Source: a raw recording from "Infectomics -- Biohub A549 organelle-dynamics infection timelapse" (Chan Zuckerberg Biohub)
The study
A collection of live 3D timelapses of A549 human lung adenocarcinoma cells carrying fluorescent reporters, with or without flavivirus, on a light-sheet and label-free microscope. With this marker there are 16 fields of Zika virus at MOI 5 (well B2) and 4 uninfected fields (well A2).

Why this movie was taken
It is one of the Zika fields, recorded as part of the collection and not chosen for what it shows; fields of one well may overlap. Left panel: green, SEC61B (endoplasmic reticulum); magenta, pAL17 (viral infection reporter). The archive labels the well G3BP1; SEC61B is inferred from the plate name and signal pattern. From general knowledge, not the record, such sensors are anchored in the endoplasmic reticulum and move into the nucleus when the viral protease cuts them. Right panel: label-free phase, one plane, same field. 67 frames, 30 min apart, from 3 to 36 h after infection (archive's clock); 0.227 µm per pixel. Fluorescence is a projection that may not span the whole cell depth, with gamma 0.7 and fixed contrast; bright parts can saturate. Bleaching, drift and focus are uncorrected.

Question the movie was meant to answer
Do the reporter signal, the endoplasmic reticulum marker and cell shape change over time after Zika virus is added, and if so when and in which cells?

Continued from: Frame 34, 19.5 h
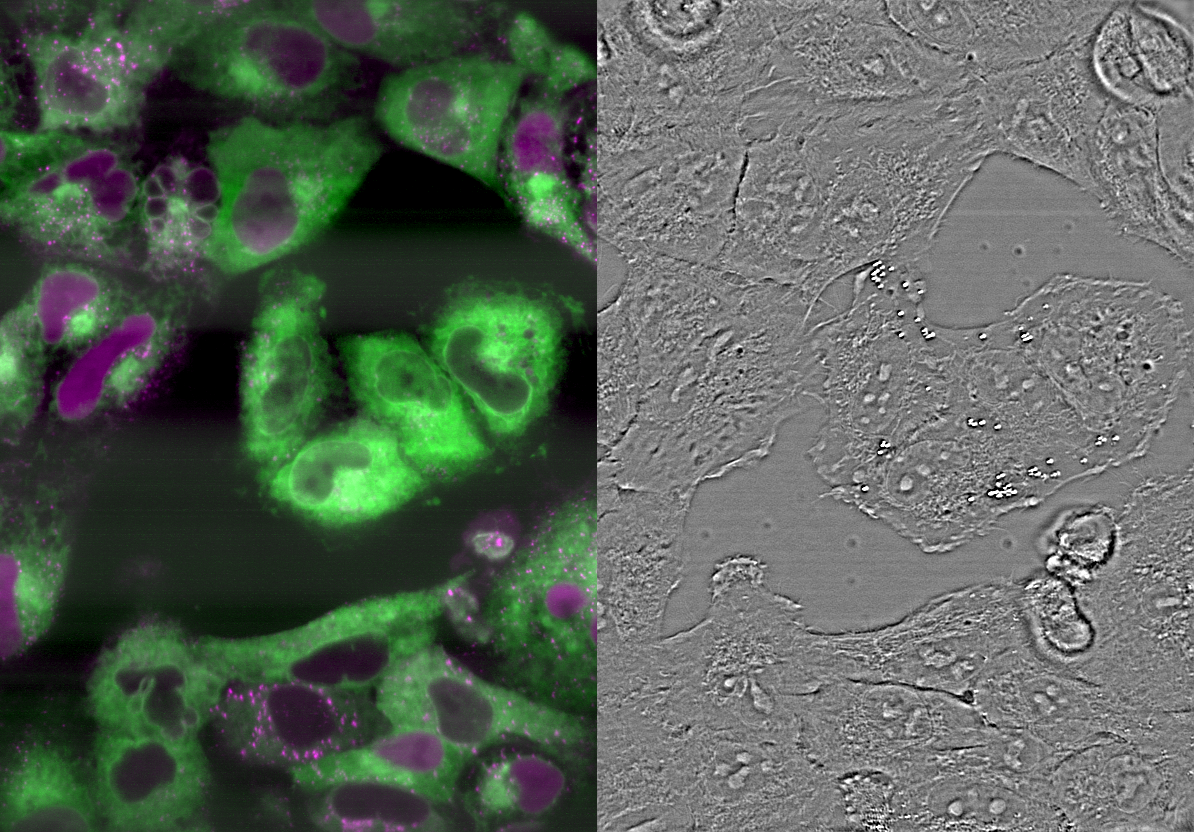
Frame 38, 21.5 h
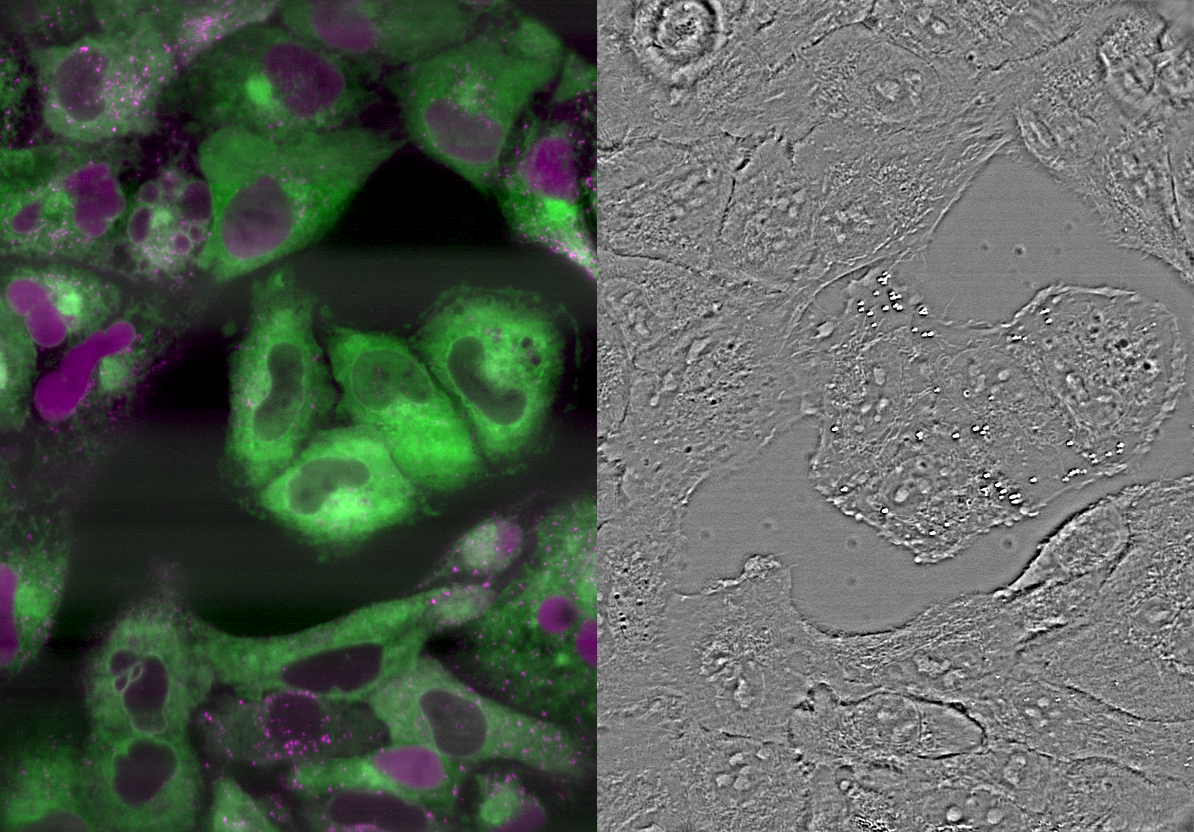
The cells with the strongest nuclear pAL17 are now deforming around condensed ER. In the low-SEC61B pair, one nucleus bends into two broad lobes beside a tight SEC61B patch from 20 h, and its elongated partner narrows at the waist by 20.5 h. Compact patches also sharpen in a top-island cell and the upper-right cell. This combination fits viral replication membranes pressing on nuclei better than either sign alone, though centrosomal ER crowding could do the same. One ER-rich cluster nucleus also becomes bean-shaped by 21.5 h without a pAL17 rise, so nuclear shape does not by itself report infection.

The lower-island division completes successfully: its daughters are still round at 20.5 h, flatten by 21.5 h, and re-form nuclei with visible pAL17 in at least one, probably by reimport. The upper-right rounded pair flattens only by 21.5 h, so its long rounding ended in slow recovery rather than death. The rosette keeps rearranging, with smaller lobes emerging and little pAL17 gain, while its sister's lobes hold about twice the signal they had at 16.5 h.

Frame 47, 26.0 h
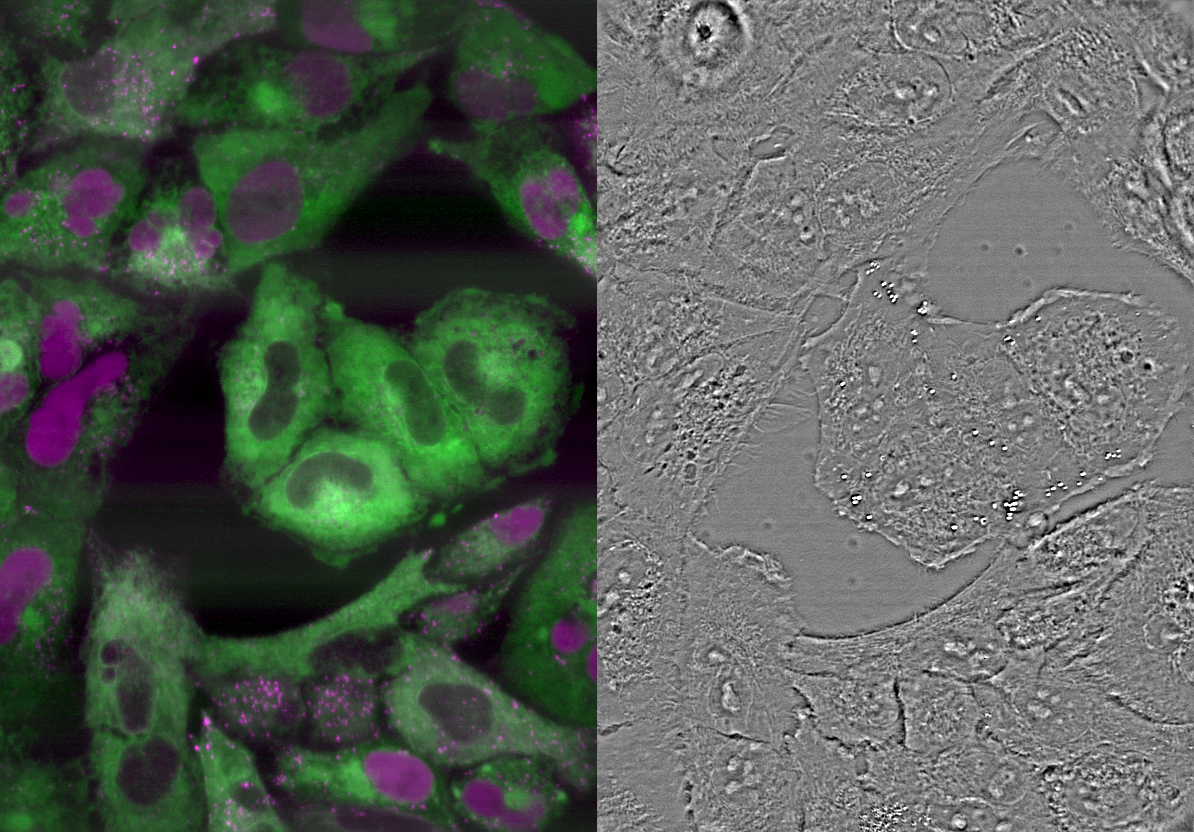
Probable protease reporting reaches more cells, while those reporting most strongly now look more granular. In the low-SEC61B pair, nuclear pAL17 stays high, but the compact ER patches beside the nuclei loosen, and dark granules or vacuoles crowd the cytoplasm from about 24 h. Viral vacuolation or lipid droplet build-up is plausible, though stress would look similar. Elsewhere the ER knots persist: a daughter of the lower-edge division now holds a round SEC61B ball with its pAL17-positive nucleus bent around it, a shape absent from the uninfected fields examined.

The rosette opens by 23 h into petals around ER and puncta, then into fewer, larger lobes on one side. Its diffuse pAL17 rises from about 23 h, several hours after its sister's, which fits late protease release, although lobe thickening may contribute. Of the earlier lower-island daughters, one builds clear nuclear signal while its sister stays dimmer, so reimport alone may not explain the difference.

A neighbouring puncta-rich cell draws in at 22 h, is round by 22.5 h with its puncta gathered, and is two cells by 23.5 h. This prompt division shows mitosis is not generally blocked. In contrast, the top-edge cell rounded at 16.5 h has neither respread nor visibly divided, so arrest or death is possible. The ER-rich cluster's nuclei stay dark although its ER carries sensor.

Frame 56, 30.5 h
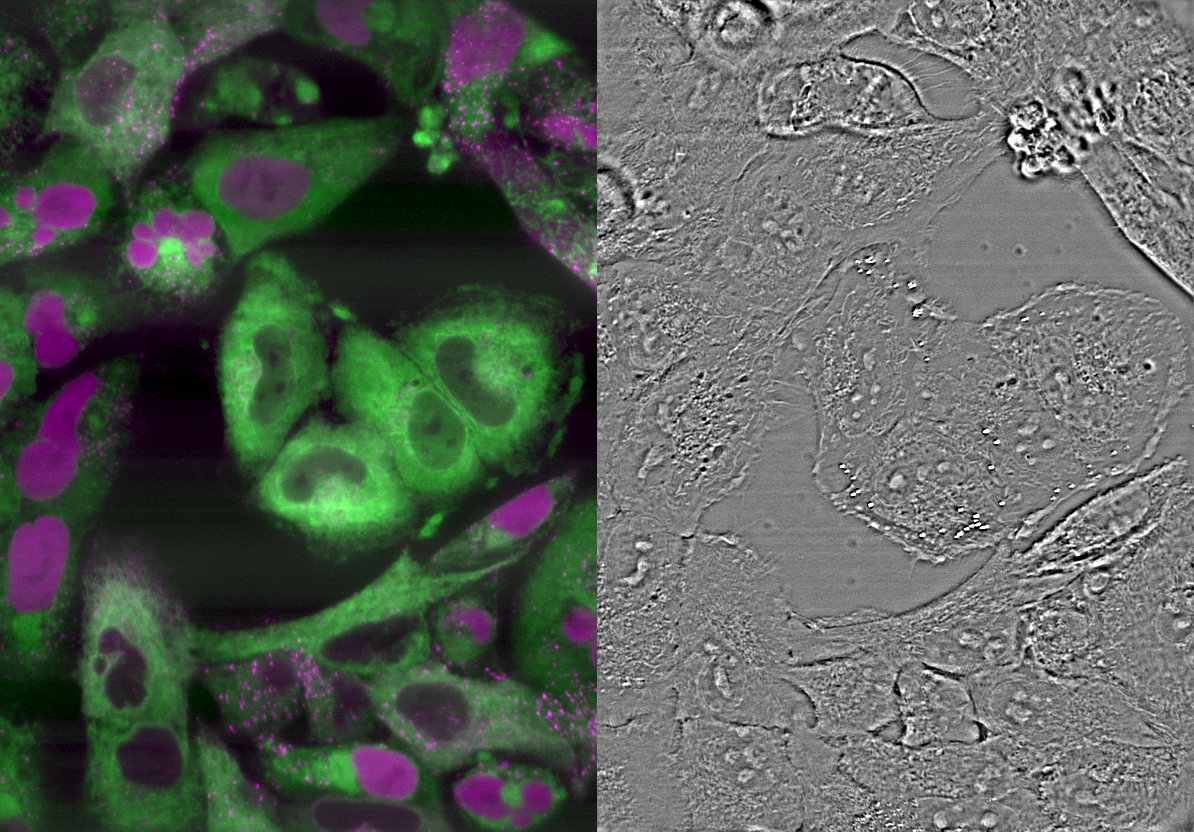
Cell death now appears in the upper island. The moderately pAL17-positive cell above the gap is intact at 27.5 h, breaks into blebs by 28 h and stays a refractile, SEC61B-filled cluster, as in apoptosis, while a pAL17-positive neighbour moves into its place. Another upper-island cell, one of those with a sharp ER patch, keeps a pAL17-positive nucleus until 28 h, then by 29 h has drawn onto retraction fibres, lost its diffuse nuclear signal and gathered its ER into globs. Dividing cells in this field did much the same, so mitotic entry is the likelier reading, although leaking membranes remain possible. The elongated upper-right cell also spills its nuclear pAL17 into the cytoplasm by 30.5 h. Zika cytopathic effect is plausible for the death, but light stress is possible, and the strongest reporters survive, so pAL17 level alone does not predict death.

The rosette nucleus closes again around a bright ER knot while all its petals gain pAL17. The lower-edge daughter repeats this geometry, with two pAL17-positive lobes flanking its ER ball. This strengthens the case for late protease release and for a link between condensed ER and infection.

The ER-rich cluster's nuclei stay dark and its cells intact, although a cleft opens between two members. The puncta-rich lower pair also shows no clear nuclear rise.

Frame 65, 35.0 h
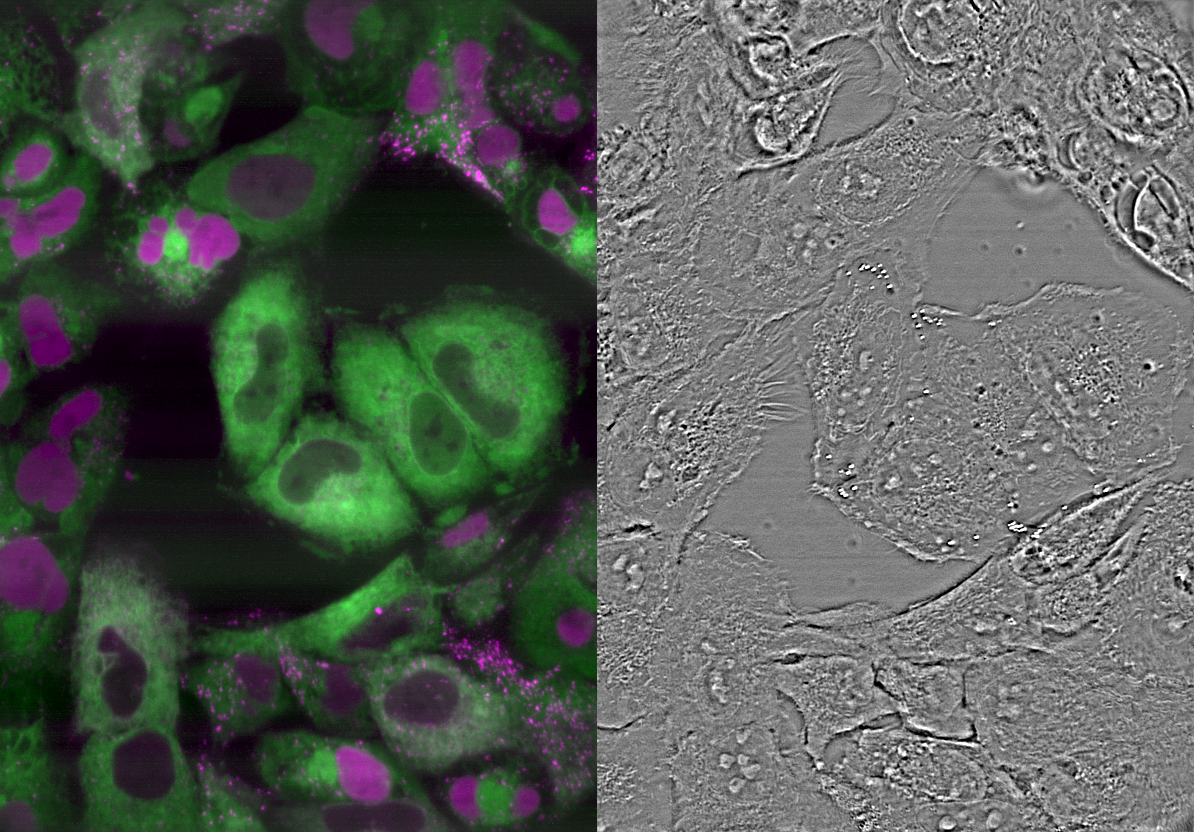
Two reporter-positive upper cells divide. The shrunken upper-island cell is round by 32 h, two-lobed by 33 h and respreading as two bodies by 35 h, about 4.5 h after its nucleus emptied. pAL17 returns by 34 h in one daughter's small nucleus and faintly in the other, probably by reimport. The elongated upper-right cell is faster: it pulls in at 31 h, is round by 31.5 to 32 h and looks paired by 33 h. By 33.5 h both its nuclei refill with pAL17, and one daughter has ER-bounded rounded compartments beside its nucleus, perhaps a fault of envelope reassembly or swollen ER. Reporter-positive cells can therefore still divide.

Some early reporters meanwhile lose nuclear signal. The elongated nucleus of the low-SEC61B pair drops by about 40% between 31 and 34 h, the left-edge nucleus falls too, and the wedge-shaped nucleus of one lower-island daughter shrinks from view by 33.5 h beside a round ER ball. The strongest lower-island nucleus and the rosette do not fall, so bleaching is not enough; leakage, sensor turnover, nuclear thinning or movement out of the imaged depth could explain it.

The blebbed cell remains the one convincing death. Its SEC61B disappears by 34 h, before its refractile fragments disperse, suggesting membrane breakdown, though loss from the imaged depth is possible. The rosette opens again into broad pAL17-positive lobes around its ER knot. The ER-rich cluster stays spread with dark nuclei.

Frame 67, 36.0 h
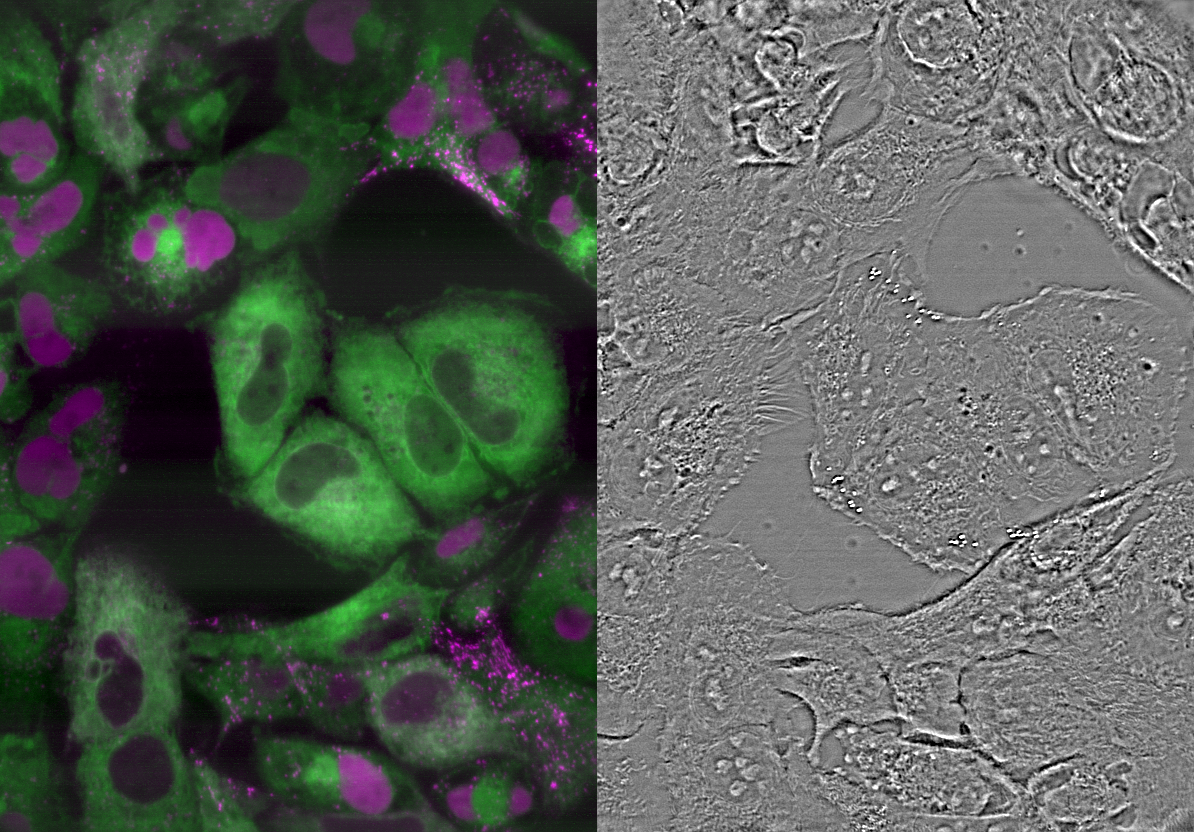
The infected-looking cells end the movie still alive and remodelling, with membrane stress at their nuclei but no new death. In the right-edge daughter of the recent division, SEC61B still outlines rounded compartments beside a pAL17-positive nucleus that narrows by 36 h, next to its ER knot. Zika produces ER-derived vacuoles in other cells (PMC6971992), but these compartments have been present since mitotic exit, so imperfect envelope or ER reassembly is at least as likely. The rosette's lobes round up around their ER knot, the lower-edge daughter keeps two lobes around its enlarged ER ball, and the left-edge cell's small oval nucleus becomes larger and lobed from 35.5 h, probably by unfolding or turning.

The ER-rich cluster keeps dark nuclei; a few ER-excluding spots in one member are probably vacuoles or lipid droplets. Puncta line the upper gap's edge as its cell draws a smooth arc, and they crowd a process that has pushed between lower-island cells.

Overall, probable protease reporting began around 15 to 17 h and spread cell by cell, without predicting division or death. Two uninfected fields show no such nuclear gain and no compact ER knots up to 36 h, so a viral cause is well supported for the reporter and likely for the knots, while nuclear lobing, slow mitosis and the single death remain unassigned.

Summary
These A549 cells carry an ER-membrane marker and a sensor expected to enter the nucleus when the Zika protease, made on that membrane, cuts it. From 3 to about 14 h the cells mostly behaved as motile, dividing epithelium: two neighbours rounded by 8.5 h and were pairs by 9.5 h. Diffuse nuclear pAL17 then rose in a few cells from 15 to 16.5 h, spread cell by cell to about 30 h, and remained in many at 36 h, although some early reporters dimmed after 31 h. In two uninfected fields nuclei did not gain pAL17 in this way and generally stayed darker than their cytoplasm. This fits staggered viral protein production, by unequal timing of first infections or later spread. Several reporting cells gathered SEC61B into compact knots beside bent or lobed nuclei, as replication membranes might; some knots preceded the reporter and some later loosened. Division continued, sometimes slowly, including in reporter-positive cells. One cell died convincingly, blebbing by 28 h. Four ER-rich cells kept dark nuclei and stayed attached and spread throughout.

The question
Mostly yes for the reporter. Nuclear pAL17 changes clearly: compare 3.0 and 13.0 h with 19.5, 26.0 and 36.0 h. The left-edge and upper-right cells lead by 16.5 h; the low-SEC61B division pair follows from about 17.5 h with several lower-island cells, then the rosette's sister (18 to 19 h) and the rosette (from 23 h); the ER-rich cluster does not. SEC61B changes less uniformly, with compact knots in some cells from about 14 h, prominent again at 30.5 to 36.0 h and not seen in the uninfected fields examined. The field's overall SEC61B dimming, by about a third, is matched in uninfected fields, so it needs no viral cause. Most large shape changes were divisions, and only one death was convincing; a top-edge cell that rounded at 16.5 h and stayed round for more than 14 h is unexplained. The controls come from another well, and viral staining is still needed cell by cell.

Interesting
1. One daughter's nucleus repeatedly opens and closes as a rosette around an ER and puncta hub (13 to 36 h), and a lower-edge daughter ends with nuclear lobes flanking an ER ball. The rosette's lobing begins before its pAL17 rise, and uninfected cells can have simpler lobed nuclei, suggesting centrosomal microtubule pulling on a soft envelope, perhaps after faulty mitosis and perhaps reinforced later by virus-driven ER clustering at the centrosome, as reported in A549 (PMC13288479). The reshaping is clear; its cause is uncertain. Test with lamin, tubulin, chromatin and double-stranded RNA labels, and nocodazole or dynein inhibition, with and without virus.

2. The four ER-rich cells show no division in 33 h and no nuclear pAL17 rise, although their ER carries the sensor well above the level of sensor-free cells. They may be arrested, poorly permissive or simply uninfected. The behaviour is clear; resistance is a guess. Stain for viral envelope protein, double-stranded RNA and p21.

3. Mitotic rounding varied from about 1 h to several hours (upper-right cell, 14 to 21.5 h, including slow respreading; an upper-island cell took about 4.5 h from nuclear emptying to cleavage). Viral or light stress may delay mitosis; confidence is low. Compare durations with chromatin and spindle labels, with and without virus, at different light doses.

